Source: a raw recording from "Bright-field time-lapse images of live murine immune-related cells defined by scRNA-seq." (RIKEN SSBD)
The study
The depositors filmed single live mouse cells in bright field, then isolated each with an automated cell picker and assigned its type by single-cell RNA sequencing. One set covers three cell lines (T cell, leukemia, hematopoietic progenitor), the other primary blood cells (CD4+ T, CD8+ T and B cells).

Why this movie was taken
It is one of many recordings in a collection pairing live-cell images with sequencing-defined types, and was not chosen for any event. It shows one cell of the T cell line, imaged in a mixture of the three lines (inferred from the file name). No treatment or control is recorded; medium, temperature and substrate are unknown. Greyscale transmitted light, Nikon Ti2-E, 20x objective, one focal plane; there is no reporter, and brightness depends on optical contrast and focus. 30 frames, 1 min apart, 0 to 29 min. The field is a 32 x 32 µm crop, apparently re-centred on the cell in each frame, so travel cannot be read and background objects may shift. Frames were enlarged 4x (0.08 µm per pixel as shown) with fixed contrast; none were dropped or averaged.

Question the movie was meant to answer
How do the outline, size and internal texture of a single cell of this type look in bright field, and do they change over 29 minutes?

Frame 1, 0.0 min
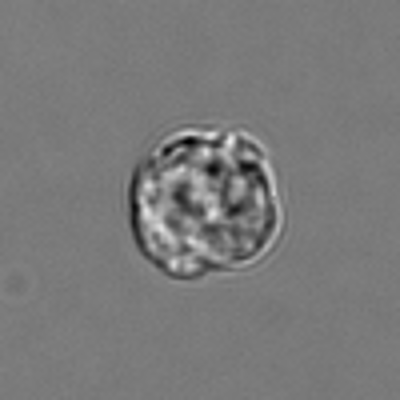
The system is a single mouse T cell-line lymphocyte. In such cells a large nucleus fills most of the volume, leaving a thin shell of cytoplasm that holds mitochondria, vesicles and the centrosome. Beneath the plasma membrane, a thin actin cortex pulled on by myosin II keeps the cell rounded. Where that cortex weakens or detaches, internal pressure can push out a bleb; where actin polymerises, the membrane can ruffle or extend. Lymphocytes remodel this edge within seconds to minutes, so one-minute sampling should catch lasting changes of shape but miss the fastest ones. The recording asks how stable the outline, size and internal texture are over half an hour without a recorded stimulus.

At the start the cell is compact and about 12 µm across, larger than a typical resting primary T cell and fitting a growing line. It has no leading edge or trailing uropod, so it is not clearly polarised. Its surface is uneven, though: a low, rounded bulge is set off by a shallow notch at one margin, and the opposite margin is creased, probably by cortical folds or small blebs. Its coarse interior probably mixes organelles, nuclear structure and surface folds, which one unlabelled focal plane cannot separate. The continuous edge suggests an intact cell, but does not prove viability.

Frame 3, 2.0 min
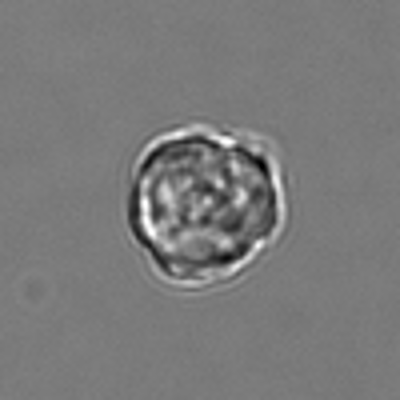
The T cell's edge is being actively remodelled, and single surface features last only about a minute. The rounded bulge present at the start is gone by 1 min, leaving that margin smooth, while the neighbouring side swells into a broad, blunt corner. By 2 min this corner has flattened, a low shelf edges the margin where the first bulge lay, and a thin, faint lobe lies outside the creased margin. This turnover suits blebs, which in other cells inflate in about 10–30 s where the cortex yields and retract over 1–2 min as an actin cortex rebuilds beneath them (PMC4632591). Thin actin-driven ruffles could also explain the faint lobe.

The cell measures about 12 µm across at first and 13 by 12 µm at 2 min, its outline roughly 9% larger than a minute before. The rim brightens over the same minute, so flattening, the new shelf or a focus change could account for this, and swelling cannot be read from it. No side holds a lasting front. The interior pattern also changes too much to follow individual organelles. Rolling or a focus shift could contribute, although the persistent creasing in one region argues weakly against a large roll.

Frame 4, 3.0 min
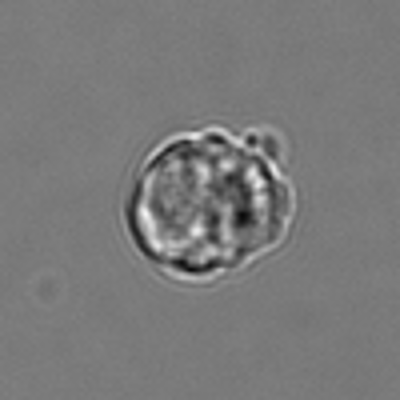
The T cell's protrusive activity is now concentrated on one side. A broad lobe, nearly 2 µm deep, has pushed out next to the creased margin. The faint lobe there persists with a distinct bead about 1 µm wide at its base and a fainter second body about 2 µm from it. Meanwhile the shelf on the opposite side has been reabsorbed, leaving that margin smooth. The broad lobe is clear of coarse granules, and a line resembling the former edge remains at its base. That suits a bleb, with membrane lifting off the cortex and filling with cytosol, but a thin actin-rich sheet that excludes organelles would look similar.

The cell is slightly longer toward the lobe, at about 13 by 11.5 µm, with no gain in outline area, so contents have probably shifted rather than volume grown. Coarse bodies now lie mainly toward the protruding side, with a smoother, rounded region opposite that may be the nucleus. This could be the start of polarity, but one minute of bias, with rolling or refocusing possible, cannot establish it.

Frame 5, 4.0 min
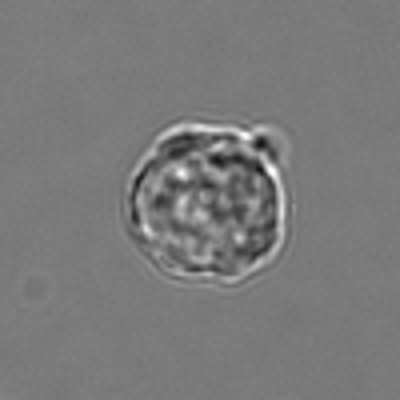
The T cell has withdrawn its broad lobe within a minute and is protruding elsewhere, so the one-sided bias at 3 min was not the start of stable polarity. The margin that carried the lobe is now a smooth, taut arc. Fast, complete recovery suits a bleb pulled back by a rebuilt actomyosin cortex, although a collapsing actin sheet remains possible. A new shallow cap, roughly 1.5–2 µm deep, occupies the margin on the other side of the beaded lobe, with dark streaks at its base that may mark the earlier cortex or displaced organelles.

The beaded lobe has persisted since at least 3 min, and its faint outer part since 2 min, so not every surface feature turns over in a minute. It may be a steadier ruffle or an attached vesicle. The cell is again nearly round, about 12.5 µm across. The smooth region has given way to even mottling, which weakens its reading as the nucleus; rolling or refocusing could contribute.

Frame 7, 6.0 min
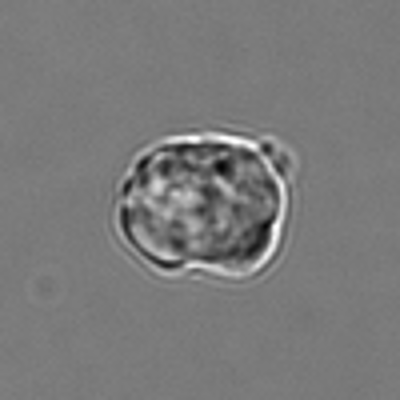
The T cell is shifting from nearly round to oblong, about 13.5 by 11.5 µm at 6 min, with only about a 5% gain in projected area. That suits redistribution of contents rather than swelling, though height is not visible. The cap seen at 4 min has largely gone by 5 min, leaving a small notch that smooths out by 6 min, again consistent with bleb retraction or ruffle collapse.

On the opposite margin, a slight dip deepens over the two minutes into a notch between two blunt bulges. Actomyosin may be pulling in there while weaker neighbouring cortex yields, or the bulges may simply be growing beside it. With no matching indentation across the cell, this does not look like a division furrow.

The beaded lobe persists with both of its dark bodies, still about 1.5–2 µm apart, so it is probably a lasting ruffle or attached vesicles. The smooth region reappeared at 5 min, then blurred into mottling, so rolling or refocusing still limits its reading as the nucleus.

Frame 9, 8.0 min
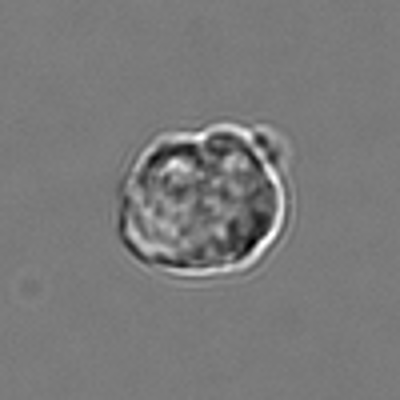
The T cell has relaxed the notch seen at 6 min and is now bulging on the opposite margin, so its contractile pattern is still shifting. The notch is almost flat by 7 min and smoothly convex by 8 min. This full recovery further weakens any reading as a division furrow and fits local actomyosin tension easing or its neighbouring bulges retracting.

Beside the beaded lobe, a low swelling at 7 min becomes a distinct dome by 8 min, about 4 µm wide and 1 µm high. A dark curved line beneath it could be the older cortex under a bleb, or a membrane fold. Its presence in two successive frames suggests slower growth than a single fast bleb, though repeated blebbing could look the same.

The cell stays oblong, about 13.5 by 11.5 µm, its long axis turned by roughly 15° since 6 min. The beaded lobe and a dark patch inside the far flank both keep their places, arguing against a large roll, while finer texture still changes. The axis has therefore probably turned by reshaping of the edge rather than by rotation of the whole cell.

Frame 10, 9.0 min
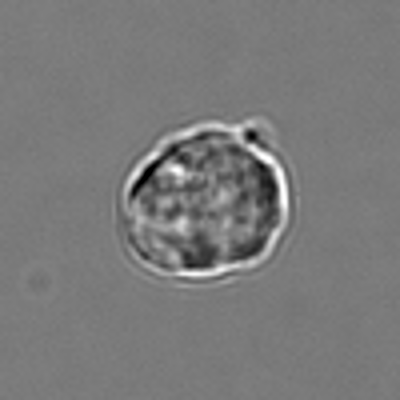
The T cell has taken back the dome beside the beaded lobe within a minute. Its notch has opened into a gently convex margin, and the dark line beneath the dome is gone. That quick recovery suits a bleb recaptured by rebuilding actomyosin cortex, although a fold flattening out remains possible. The neighbouring shoulder has straightened into a slope backed by a sharp dark band, probably a taut edge or submembrane fold rather than an identifiable organelle. Across the cell, shallow dents now make the smooth flank slightly scalloped, so remodelling has moved on again without a lasting front.

The beaded lobe is still attached, but one compact bead now dominates and the second is only a faint streak; the bodies may have merged, moved or left focus. The cell has rounded a little, to about 13.5 by 12 µm. The dark patch cited at 8 min as a fixed landmark has broken up or shifted, so it no longer argues against rolling. The bead itself has slid about 1 µm along the margin, so it argues against rolling only weakly.

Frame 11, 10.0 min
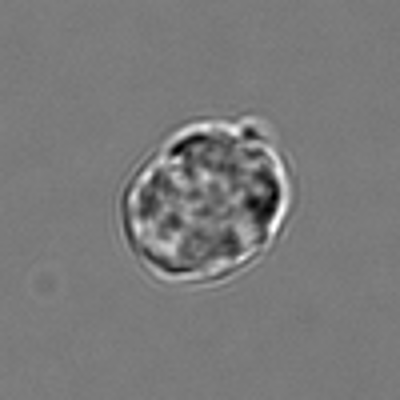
The T cell has raised a dome beside its beaded lobe again, a minute after withdrawing one from about the same region. The new dome is about 6 µm wide and 1 µm high, ends in a sharp notch, and has a dark crescent beneath it. Repeated bulging here suggests a weak or poorly anchored patch of cortex that blebs, is recaptured by actomyosin and yields again. A membrane fold or ruffle could look similar. The dark band along the neighbouring slope has vanished, and the crescent now lies closer to the lobe, so both may be one fold shifting along the edge.

Across the cell, the scalloped flank has smoothed, and dark material inside the side margin has gathered into a denser patch, perhaps clustered organelles. The cell is oblong again at about 13.5 by 11.5 µm, without a clear front. The lobe remains attached, its bead now less compact. Edge contrast has changed along several margins, so a small tilt or focus shift may account for some of the internal rearrangement.

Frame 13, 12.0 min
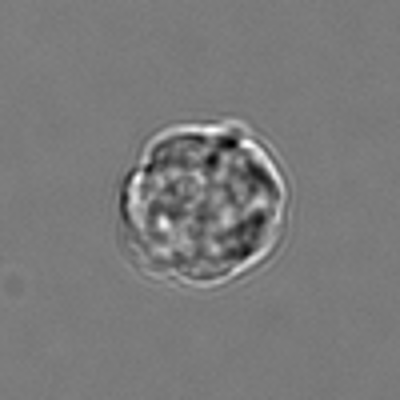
The T cell is protruding from two margins at once, while its longest-lived surface lobe loses height. By 11 min the dome beside the beaded lobe has flattened into a slope, and the far end of the cell has become blunt and clear of coarse granules. By 12 min a broader bulge, about 8 µm wide, rises from the same upper region, strengthening the case for a repeatedly yielding cortex there. Opposite the beaded lobe, a faint, granule-free lobe about 1.5 µm deep has appeared. Its low contrast suggests a thin actin sheet or a shallow bleb.

The beaded lobe stands clear at 11 min, but is only a low bump at 12 min, with one dark body level with the cell edge and another deeper inside. The bead has also crept about 2.5 µm along the margin since 7 min, always in the same direction. A small roll carrying the lobe over the surface, surface flow or local retraction could each explain this; uptake of the bodies is not shown. That weakens its use as a fixed landmark. The cell is rounder, about 13 by 12 µm, still without a stable front.

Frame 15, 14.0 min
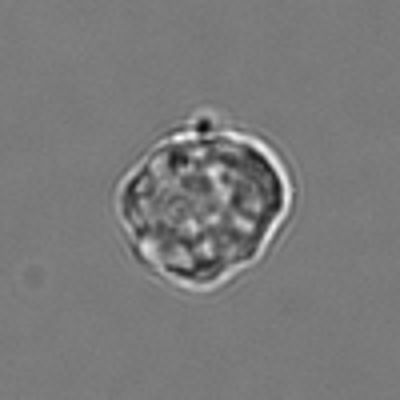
The T cell inflates and then reabsorbs a protrusion within about two minutes. The faint, granule-free lobe opposite the beaded lobe swells by 13 min into a rounded knob about 3 µm wide, split from its neighbour by a sharp notch. By 14 min the notch has gone and both bulges have merged into one blunt end. Rounded, clear and quickly lost, the knob makes a bleb more likely than the thin actin sheet suggested at 12 min; actomyosin rebuilding beneath it probably drew it back. A short pale line at the margin facing the notch at 13 min is also gone by 14 min, so the pair was not a lasting division furrow.

The beaded lobe is only a low cap at 13 min, but by 14 min a compact bead about 1 µm wide stands outside the edge. If it is the same body, it has moved about 2.5 µm along the margin since 12 min, continuing its earlier drift, and a dark body inside is displaced the same way. A small roll is therefore plausible, and the low lobe at 12 min need not have been retraction. Attached debris or a released vesicle could also explain the bead.

The cell is about 13.5 by 12.5 µm, without a stable front. Its more uniform rim may partly reflect focus.

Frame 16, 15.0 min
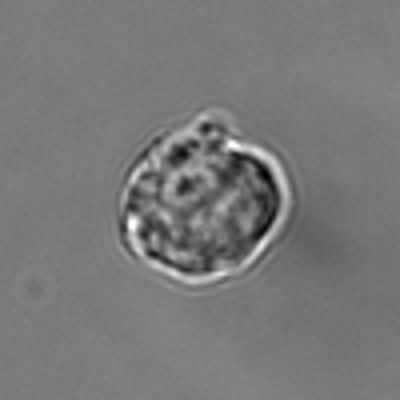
The T cell again has a membrane lobe around or beneath its bead, while most of the rest of its margin has drawn smooth. The lobe, about 3 µm wide and 2 µm high, ends in a sharp notch and contains the bead near its tip plus fainter bodies toward its base. Cytosol has probably pushed into this recurrently yielding region as a bleb, perhaps carrying granules, though an actin ruffle or a roll bringing an existing lobe into profile would look similar. Its return makes the free debris or released vesicle suggested at 14 min less likely.

The opposite bulge has flattened and the dent beside it has straightened, consistent with cortical tension pulling that side taut. The body is about 13 by 11.5 µm without the lobe, so contents may have shifted toward it. A dark, ringed spot now stands out inside, possibly a vesicle or nuclear structure. A broad out-of-focus shadow crosses the field beside the cell in this minute, and the rim contrast has changed, so uneven lighting, tilt or refocusing could have revealed the spot.

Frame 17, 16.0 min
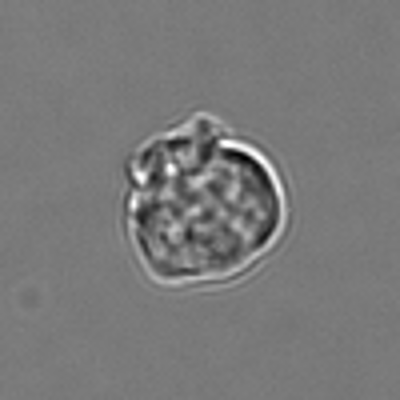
The T cell has kept its beaded lobe for another minute but reshaped it from a rounded knob into a pointed, broad-based peak, still nearly 2 µm high. A bleb inflated by pressure should stay rounded, so the 15 min preference for a bleb is weaker. An actin-supported ruffle, or a bleb collapsing into folds as its cortex rebuilds, now fits at least as well. The bead has given way to a dark streak about 3 µm long, running from near the tip into the body, which could be a membrane fold or granules lined up.

Beside the lobe, a creased shoulder is now set off by a notch, with a sharply bright granule just inside it. The flank below has drawn in and ends in a blunt corner, probably under local cortical tension. The body is rounder, about 13 by 12 µm without the lobe, so this tension has not lengthened the cell or clearly changed its size.

The ringed spot has dissolved into even mottling and the passing shadow is gone, so the spot was probably a transient view through lighting, tilt or focus rather than a fixed structure.

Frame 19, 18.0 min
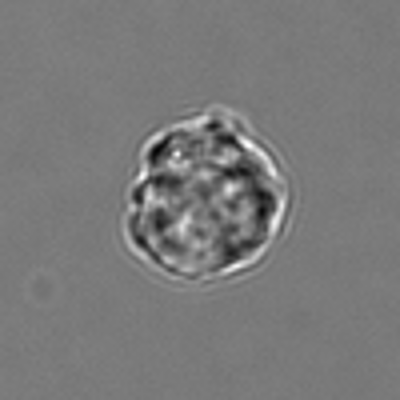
The T cell relaxes into a smooth shape and then bulges broadly on its lobe-bearing side. By 17 min the creased shoulder, notch and blunt corner have rounded out, consistent with an evening-out of cortical tension. By 18 min a cap about 4 µm deep stands above shallow indentations on both flanks, with dark bands running inward from them. Unlike the clear lobes seen earlier, it holds coarse granules, so contents have probably been pushed into it, perhaps by contraction at its base. Overlapping folds, tilt or refocusing could exaggerate the boundary. The indentations are shallow and new, too little evidence for a division furrow.

The pointed peak has become a low, faint cap with a compact dark body at its base, so the streak at 16 min may have been granules briefly lined up. The bright granule inside the shoulder keeps its place within about 1 µm for both minutes, arguing against a large roll. The body is about 13 by 12.5 µm, no larger in outline than at 16 min, so the cap was made by redistribution rather than by growth.

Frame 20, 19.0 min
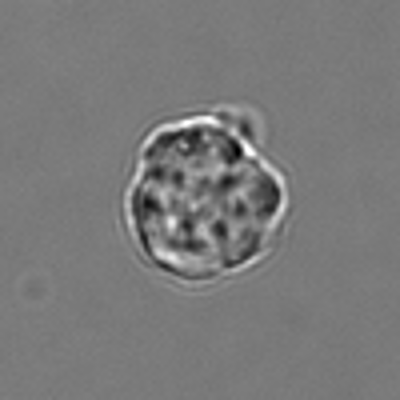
The T cell has loosened its broad cap and pushed its beaded lobe out again beside it. The dark bands beneath the cap have broken into separate spots and only a shallow dip remains on one flank, so the bands were probably transient folds or clustered organelles. This weakens the 18 min suggestion that contraction at the cap's base pushed contents into it, and gives no support to a division furrow.

The lobe now spreads as a faint veil about 4 µm wide and 1.5–2 µm high, with a dark body outside a sharp, continuous cell edge. If this is the same body, it has shifted about 2 µm, while the bright granule inside moved less than 1 µm. Local membrane movement therefore fits better than a whole-cell roll alone; the thin veil suits an actin ruffle, though a shallow bleb remains possible.

The neighbouring flank has flattened into a slope ending in a blunt corner, probably from uneven cortical tension. The body remains about 13 by 12.5 µm. Crisper spots may partly reflect refocusing.

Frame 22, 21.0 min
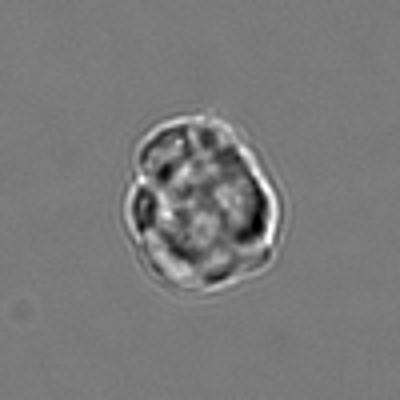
The T cell has lost its beaded veil while becoming oblong and bulging around much of its remaining margin. The veil thins to a low cap by 20 min and is almost gone at 21 min, which fits ruffle collapse or bleb retraction. A dark body now lies inside the cell near its former base, but nothing shows that this is the bead taken in.

The shallow dip seen at 19 min deepens into a sharp notch by 21 min, with bulges on either side, so cortical contraction may be focused there or the neighbouring cortex may be yielding. The opposite flank has straightened instead of indenting, which argues against a division furrow. At the far end, pale, granule-poor pockets lie outside dark curved lines, suggesting shallow blebs over earlier cortex, or membrane folds.

The body is already about 14 by 11.5 µm at 20 min and stays so, up from about 13 by 12.5 µm, with similar projected area, so reshaping is likelier than swelling. The bright granule beneath the cap, in view since 16 min, has shifted only about 1.5 µm toward the end, arguing against a large roll. Stronger internal contrast may still reflect a small tilt or focus.

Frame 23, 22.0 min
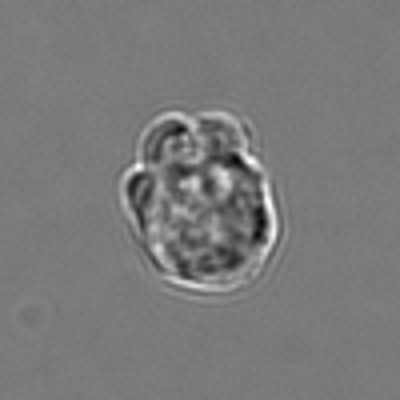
The T cell has gathered its protrusions at one end, where three rounded lobes now bulge from the granular main body. The broad cap region has split at a sharp cleft into two lobes, each about 4 µm wide and 3–4 µm high, and the bulge beyond the notch seen at 21 min now stands out as a third. Their rounded outlines and narrow clefts suit several blebs over weakened cortex, with actomyosin still holding between them. A dark arc inside one lobe may be older cortex or a fold.

At the far end, the pale pockets have gone and coarse texture reaches nearly to a smooth edge. Contraction there may have driven cytosol toward the lobes, though roll or refocusing could contribute.

The flank opposite the notch now indents too, so the 21 min argument against a furrow no longer holds; the multiple unequal lobes still favour blebbing. A small dark body outside the nearest lobe may be the bead, further weakening any case for uptake. The cell remains about 14 by 12.5 µm.

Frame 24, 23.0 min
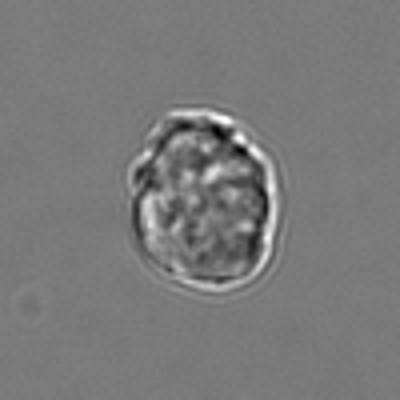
The T cell has resolved its lobed end into one continuous, blunt dome within a minute, consistent with cortex rebuilding under the blebs. The cleft between the two large lobes is gone, yet the cell is still about 14 µm long, so they did not simply retract. Coarse granules now reach nearly to the tip, stopping at a dark line beneath a pale rim about 1 µm deep. Contents have probably moved into the former lobes as the constrictions between them relaxed, though a roll carrying the clefts out of profile could look similar.

The third lobe did shrink, to a small creased bump about 1 µm high, as expected when actomyosin recaptures a bleb and its membrane folds. Both flanking indentations have smoothed, which further weakens a furrow. The body is slightly narrower, about 14 by 12 µm, so nothing suggests swelling. The small body outside the lobes is no longer distinct, and its fate is unclear.

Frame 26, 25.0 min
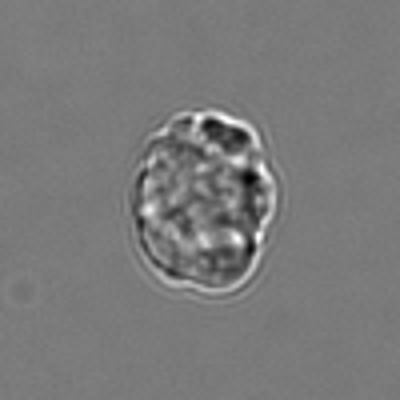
The T cell is blebbing again at its lobed end and has also started bulging along the flank, so the smooth dome seen at 23 min was only a pause. By 24 min the small creased bump has been absorbed. A pale, granule-poor cap lies over a dark line beside it, with a compact dark body about 1 µm wide at the tip, perhaps the earlier bead, though its path cannot be traced.

By 25 min the cap spans about 7 µm and is split by a bright cleft into unequal pockets, the larger one dark. Cytosol has probably pushed beneath membrane freed from its cortex, although folds or refocusing could darken the pocket. On the adjoining flank, a faint break in the edge at 24 min gives way to a bulge about 5 µm wide, ending in a notch and backed by a dark line that may be older cortex.

The opposite flank stays smooth, so a furrow remains unlikely. The cell is about 14 by 11 µm, with no clear swelling.

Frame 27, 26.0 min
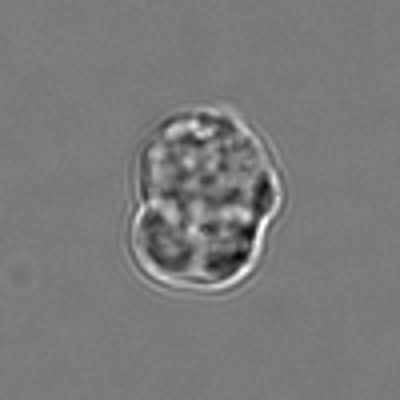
The T cell has switched its bulging from one end to the other within a minute. The cleft pockets at the formerly lobed end have given way to a smooth dome, consistent with rebuilt cortex. The far end has swollen into one broad bulge behind a notch on each flank. Inside it, two dark territories are separated by a pale line about 3.5 µm long, but the outline over them runs as a single unbroken arc, so the line is probably a membrane fold or a gap between crowded organelles rather than a cleft between two lobes. Cytosol has probably pushed there as tension rose elsewhere. A bright patch and dark spots on the bulging flank keep their arrangement, shifting only 1–2 µm, which argues against a complete flip; a partial roll or refocusing could still have brought the pattern into view.

The flank bulge has shortened to a sharper bump about 4 µm wide, its notch now steeper. The opposite flank has gained its own notch, so the 25 min argument against a furrow no longer holds. Yet the waist is shallow, nearly 10 µm across, and the pale line runs along the long axis, favouring blebbing over division. The cell is about 14.5 by 11.5 µm, with no clear swelling.

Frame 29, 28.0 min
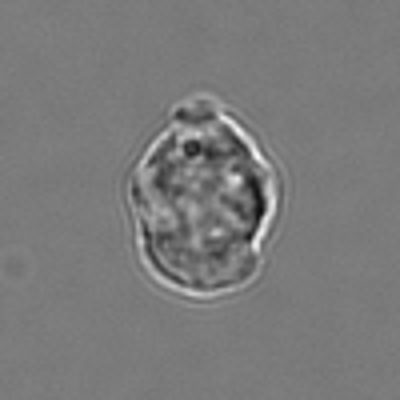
The T cell has returned its protrusive activity to the formerly lobed end, so the 26 min switch to the far end was not lasting. That end narrows by 27 min into a blunt tip holding two dark bodies about 2 µm apart. By 28 min it carries a faint cap about 4 µm wide and 2 µm high above a dark basal band. The band is darkest at its two ends, also about 2 µm apart, so it probably contains the same two bodies out of focus. Flank contraction probably pushed cytosol into a weakly anchored patch, as in a bleb, though an actin ruffle could look similar.

At the far end, the pale line and its paired dark territories are gone by 27 min, giving a pale rim and then a finely mottled dome, which further weakens division. The flank bulge spreads into a gentle arc, and the notch beside it shifts toward the dome.

A dark body about 1 µm wide near the tip holds its place for a minute and appears ringed at 28 min; it may be a vesicle or lipid droplet, with refocusing sharpening it. The cell lengthens to about 16 µm, including the cap, by 11.5 µm, more likely by reshaping than swelling.

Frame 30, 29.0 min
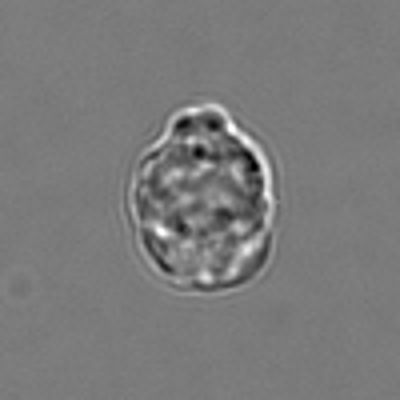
The T cell has kept its end cap for another minute but turned it from a faint veil into a sharply bounded knob, about 5 µm wide and 2 µm high. Its two dark bodies, about 2.4 µm apart, now stand out clearly. They match the pair seen at this tip at 27 min and the ends of the basal band at 28 min, so they probably persisted and came back into focus rather than newly entering the knob. The knob suits a bleb whose cortex is rebuilding. The dark body beneath moves well under 1 µm and loses its ring, so it is probably a real organelle or droplet whose ringed look depended on focus.

Beside the far end, the notch has filled into a convex bulge. An oblique pale line separates a dark pocket there, probably new blebbing or a fold. The cell shortens to about 15 by 11 µm.

Over 29 minutes, the cell's outline and texture kept changing without a lasting front or completed division. Its projected area rose by about 15% in the first six minutes or so and then levelled, partly with rim contrast, so swelling is not shown. Since 20 min the cell has stayed elongated along roughly one axis, even as the blebs moved around. Recurrent blebbing remains the likeliest process; its cause is unknown.

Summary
This T cell-line lymphocyte probably keeps its shape through a balance between internal pressure and a contractile actomyosin cortex. Where the cortex yields, cytosol can push the membrane out as a bleb, and a rebuilt cortex draws it back. In primary T cells blebs about 3 µm wide expand in about 19 s and retract in about 32 s when Arp3 is depleted, whereas control cells made lamellipodia (PMC7028084). One-minute frames may therefore join successive blebs into one. Actin-driven ruffles could explain some of the thinner lobes.

The cell began compact, about 12 µm across. From 1 to 20 min, domes, caps and knobs mostly rose and fell within one to three minutes, often beside a longer-lived lobe carrying one or two dark bodies. A broad lobe came and went between 3 and 4 min, domes appeared at 8 and 10 min, and a rounded knob at 13 min. The cell was mildly oblong at 6–11 min, then nearly round. From 20 min it stayed elongated along roughly one axis and made larger protrusions: three lobes at 22 min, a smooth dome at 23 min, a broad bulge at the opposite end at 26 min, and a new cap at 28 min that became a knob by 29 min. No side kept a lasting front, and no division or death was seen.

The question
The movie answers partly. The outline clearly changes, from nearly round with small bulges (0 min) to one-sided domes (8 min), a beaded lobe (15 min), three lobes (22 min) and an oblong, knobbed cell (29 min). Length over width is about 1.05 at the start, 1.2 at 6–8 min and 1.2–1.4 from 20 min. Size changes less. The projected outline grows about 15% in the first six minutes or so, then stays level while the cell lengthens. Outline area rises and falls with rim brightness in this cell and in two of three other cells of the line, so focus or flattening may explain much of the gain, and height is unseen; swelling is not shown. Internal texture stays coarse and granular but rearranges almost every minute. One bright granule could be followed from 16 to 21 min, keeping within about 2 µm, so a large roll is unlikely then; elsewhere rolling and focus shifts cannot be separated from organelle movement. The nucleus was never securely identified. Three other cells of this line vary widely: one nearly round, one intermediate, one oblong throughout. So one cell cannot show what is typical of its type.

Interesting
1. The margin around the beaded lobe bulged repeatedly (8, 10, 12, 15 and 18 min). It may be a patch of poorly anchored cortex. Confidence is moderate, since rolling blurs its position. Labelled F-actin, ezrin and membrane imaged every few seconds would show whether membrane separates there before actin returns; blebbistatin should reduce blebbing.

2. From 20 min the cell kept one long axis, within about 30°, while its protrusions moved between the ends and a flank. Rising contractility, weak polarity, a cell-cycle change or stress from light or handling could explain this. The change is clear, its cause is not; another cell of the line was oblong throughout, so elongation need not mean stress. Cells given different light doses, with a DNA label and a viability or annexin V probe, would help separate these explanations.

3. The bead outlasted most neighbouring protrusions, seen on and off from 3 to 19 min. It crept about 5 µm along the margin between 5 and 14 min and came partly back by 19 min, when a granule inside moved less than 1 µm. A similar small beaded lobe was seen repeatedly on another cell of this line, so chance debris is less likely. It could be a granule within a ruffle, an attached vesicle or a rudimentary uropod; in T cells lacking microtubules, uropod receptors and ezrin-family proteins still cluster while the cell blebs (PMC2808253). Confidence that it is one body is moderate. Three-dimensional imaging with membrane and lysosome dyes and labelled ezrin would show what it is.

